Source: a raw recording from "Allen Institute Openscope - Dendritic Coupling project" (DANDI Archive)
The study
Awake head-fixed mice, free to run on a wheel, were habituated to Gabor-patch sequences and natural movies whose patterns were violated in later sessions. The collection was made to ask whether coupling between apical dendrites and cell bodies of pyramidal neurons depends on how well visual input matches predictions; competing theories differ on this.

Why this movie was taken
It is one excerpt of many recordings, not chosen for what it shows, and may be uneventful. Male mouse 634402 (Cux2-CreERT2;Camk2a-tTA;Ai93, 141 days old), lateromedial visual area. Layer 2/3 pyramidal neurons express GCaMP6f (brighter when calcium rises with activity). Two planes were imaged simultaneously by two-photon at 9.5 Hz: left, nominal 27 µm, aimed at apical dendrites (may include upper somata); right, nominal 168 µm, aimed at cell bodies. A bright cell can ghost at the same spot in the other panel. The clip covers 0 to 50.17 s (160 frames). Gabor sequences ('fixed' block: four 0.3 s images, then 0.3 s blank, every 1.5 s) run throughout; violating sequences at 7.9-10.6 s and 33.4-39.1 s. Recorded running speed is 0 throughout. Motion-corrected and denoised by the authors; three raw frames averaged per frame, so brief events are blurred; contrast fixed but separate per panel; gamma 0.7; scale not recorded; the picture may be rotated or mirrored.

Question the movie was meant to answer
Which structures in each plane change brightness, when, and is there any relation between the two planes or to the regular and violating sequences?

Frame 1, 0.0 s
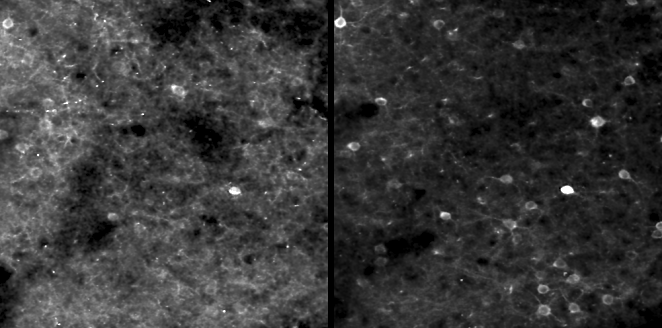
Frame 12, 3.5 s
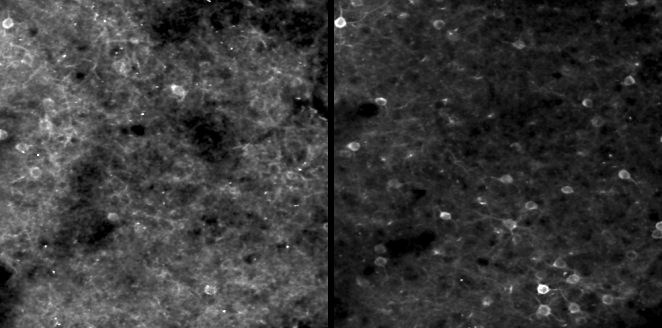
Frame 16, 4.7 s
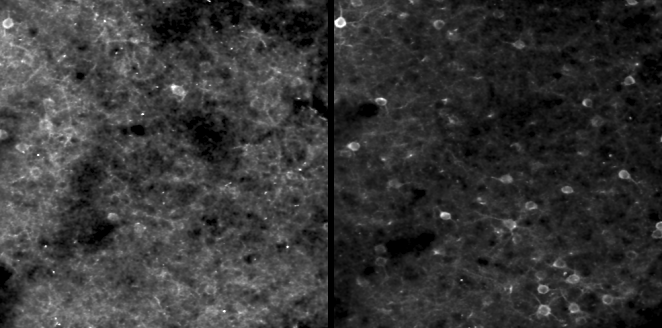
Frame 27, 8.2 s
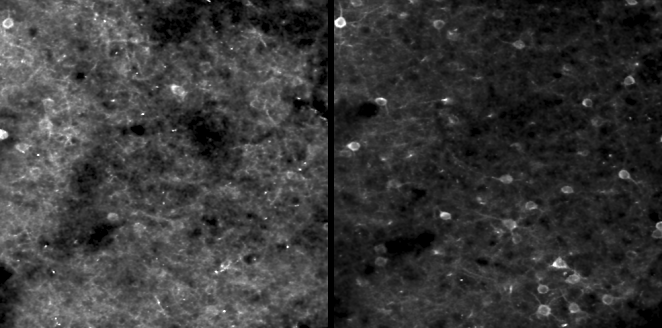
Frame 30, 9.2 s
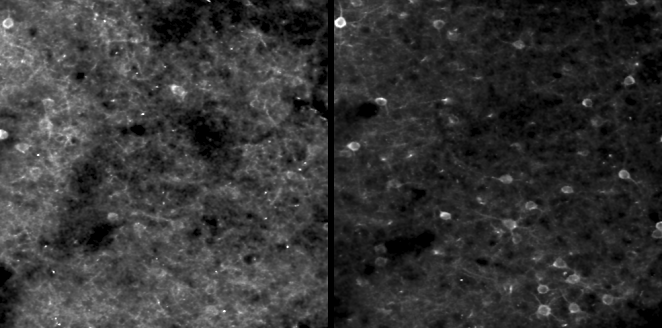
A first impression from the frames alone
A neuron that skips most cycles but, when it fires, seems locked to one phase of the 1.5 s Gabor sequence. The notes say no cell repeats with the cycle, but they looked for a response on every cycle. This soma's noted peaks (0.0, 1.6, 15.1, 18.0, 21.1, 24.0, 28.4-28.7, 43.5 and 49.5 s) all lie within about 0.2 s of a multiple of 1.5 s. The sheets show the same soma bright at 0, 15.5, 20.8, 24.3, 28.4, 44.2 and 49.5 s; the 1.6 and 18.0 s peaks rest on the notes. The violating periods (7.9-10.6 and 33.4-39.1 s) fit sequences that start near phase 0.4 s. That would put the peaks around the fourth image and the start of the blank, with onsets such as 14.8 and 20.8 s near fourth-image onset. Inference: a sparse, selective, unreliable visual response rather than spontaneous firing. From 15.1 to 24.0 s it fires on every second cycle, which might reflect refractoriness or adaptation, slow gain changes, or a stimulus feature that varies between sequences. The phase was chosen after the fact, but eight or nine events in about a fifth of the cycle is unlikely by chance.

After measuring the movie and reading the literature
A neuron that answers one image, sometimes
One visual-cortex neuron skipped about 60% of the cycles of a repeating picture sequence, but all 12 of its clear responses came at the same moment of the cycle, and what is very probably the same cell did this again the next day at a different moment.

What is not tested comes first: without the stimulus table, a receptive-field map or pupil data, the reason why this neuron skips cycles cannot be shown. What it does is clear.

In the deep plane a single layer 2/3 soma in area LM brightened 12 times in about 34 Gabor cycles, and all 12 peaks fell within about a quarter of a second of the 1.5 s cycle (R = 0.95). Counting smaller bumps gives 13 of 15 and R = 0.81. The first reader chose the phase after seeing the peaks, so I tested without choosing it: a blind scan selected 1.500 s, the two halves agreed at 1.47 and 0.02 s, and shuffles never matched it. Frame averaging cannot produce it: none of 3,000 simulated random sets reached that value. There was no movement at events and no plane-wide flicker. All listed peaks come from this soma.

The suggested every-second-cycle rhythm is not above chance, so refractoriness is unsupported. Violating sequences (2 of 6 answered, against 12 of 28 regular) are too few to address prediction.

Such cells occur in some recordings but not all. One other cell in this plane locks clearly at another phase, and a third is ambiguous. Another mouse has locked cells; two other Gabor movies gave none, one of them barely testable, and the natural-movie control is small.

The most useful check came from the next day. A blind search returned one strongly locked cell, and registration places the original neuron there, within 0.7 px and with a footprint correlation of 0.92. It was again sparse, with 12 of 13 peaks near one phase, but that phase had moved from 1.16 to 0.45 s after the inferred sequence start (p = 0.017). This is one cell in two sessions, its first half next day is looser, and the block type also changed.

The ordinary explanation is inference. In the sister dataset each image has its own patch locations, redrawn every day, and orientation changes between sequences. A cell whose receptive field meets a patch in one image, and which prefers one orientation, would respond at one phase, on a minority of cycles, and at a new phase next day. Slow gain or eye position could equally contribute to the skipping.

No paper on this dandiset was found. The nearest opened, PMC10192216, says it plots single-sequence responses of consistent V1 cells, and sparse, variable visual responses are established (PMC7018721). What remains is a tracked LM example of a known behaviour.

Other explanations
1. Chance after choosing the phase. Against: blind period scan, split halves, shuffles, correction, other movies. Below 1%.
2. Averaging, excerpting, motion or light leak. Averaging does not make locking (0 of 3,000 simulations); no motion or plane-wide signal, and two cells in one plane lock at different phases. The authors' denoising can smear time but is not given the stimulus (inference). The excerpt could misstate how often the cell responds in the session. About 1% for the locking.
3. Cross-talk from the upper plane. The upper copy is dimmer (dF/F 0.58 vs 1.32), so the upper copy is the ghost. The locked upper ROIs are these ghosts and are not counted. About 1%.
4. Skipping caused by eye position, arousal or slow gain rather than orientation. Silent stretches at 3-14 and 30-37 s suggest it; runs test not significant (15 vs 17.4, p = 0.24). Untested otherwise; about 35% as main cause.
5. Refractoriness or alternate-cycle adaptation: not above chance, and weak events at 25.56 and 1.58 s follow one cycle after others. About 3%.
6. Prediction, omission or learned sequence-position signal. No violation effect: 43/135 regular vs 9/31 violating over five locked cells, p = 0.83, with little power. The moved phase argues against a fixed clock, not against a relearned code. About 4%.

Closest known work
Nearest opened: PMC10192216 (passages): same Gabor design, layer 2/3 somata, single-sequence traces in example ROIs. Differs: V1, other mice, ROIs selected for consistency; no cell that skips most cycles in the passages read. What is left as new: one LM cell, sparse yet locked, followed over two days with a moved phase.
PMC10860604 (opened, passages): same stimulus, ROIs tracked over days, orientation decoded by image. Differs: V1, averages over sequences; no phase concentration of sparse responders in the passages read.
PMC7018721 (opened, passages): V1 responses to natural images are sparse and vary from trial to trial; same principle, other stimulus and area.
PMC8114876 (opened, passages): trial-to-trial variability in layer 2/3 cells of the same Cux2/Ai93 line with gratings; no sequences.
PMC8397750 (abstract only): V1 movie responses stable in time, variable in gain across weeks.
PMC10849505 (abstract only): V1 sequence learning and timing; a lead for the predictive reading.

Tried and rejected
Alternate-cycle firing (not above chance). Clustering of responses in time (p = 0.24 for the target; one cell in rec_15984988 did cluster, p = 0.01, uncorrected among six). Effect of violating sequences (none detectable, little power). Co-selection of cycles with other cells as a sign of shared orientation (2 vs 2.3 expected; 1 or 4 vs 2.3 depending on alignment): uninformative. Global or motion signal at 1.5 s (absent). Averaging as a cause (0 of 3,000). Following the cell to the 106-day natural-movie session: only a small bright spot, identity uncertain. Counting (122,262) as a locked cell was withdrawn after a check. Image assignment is limited by 0.3 s frames and an inferred sequence start.

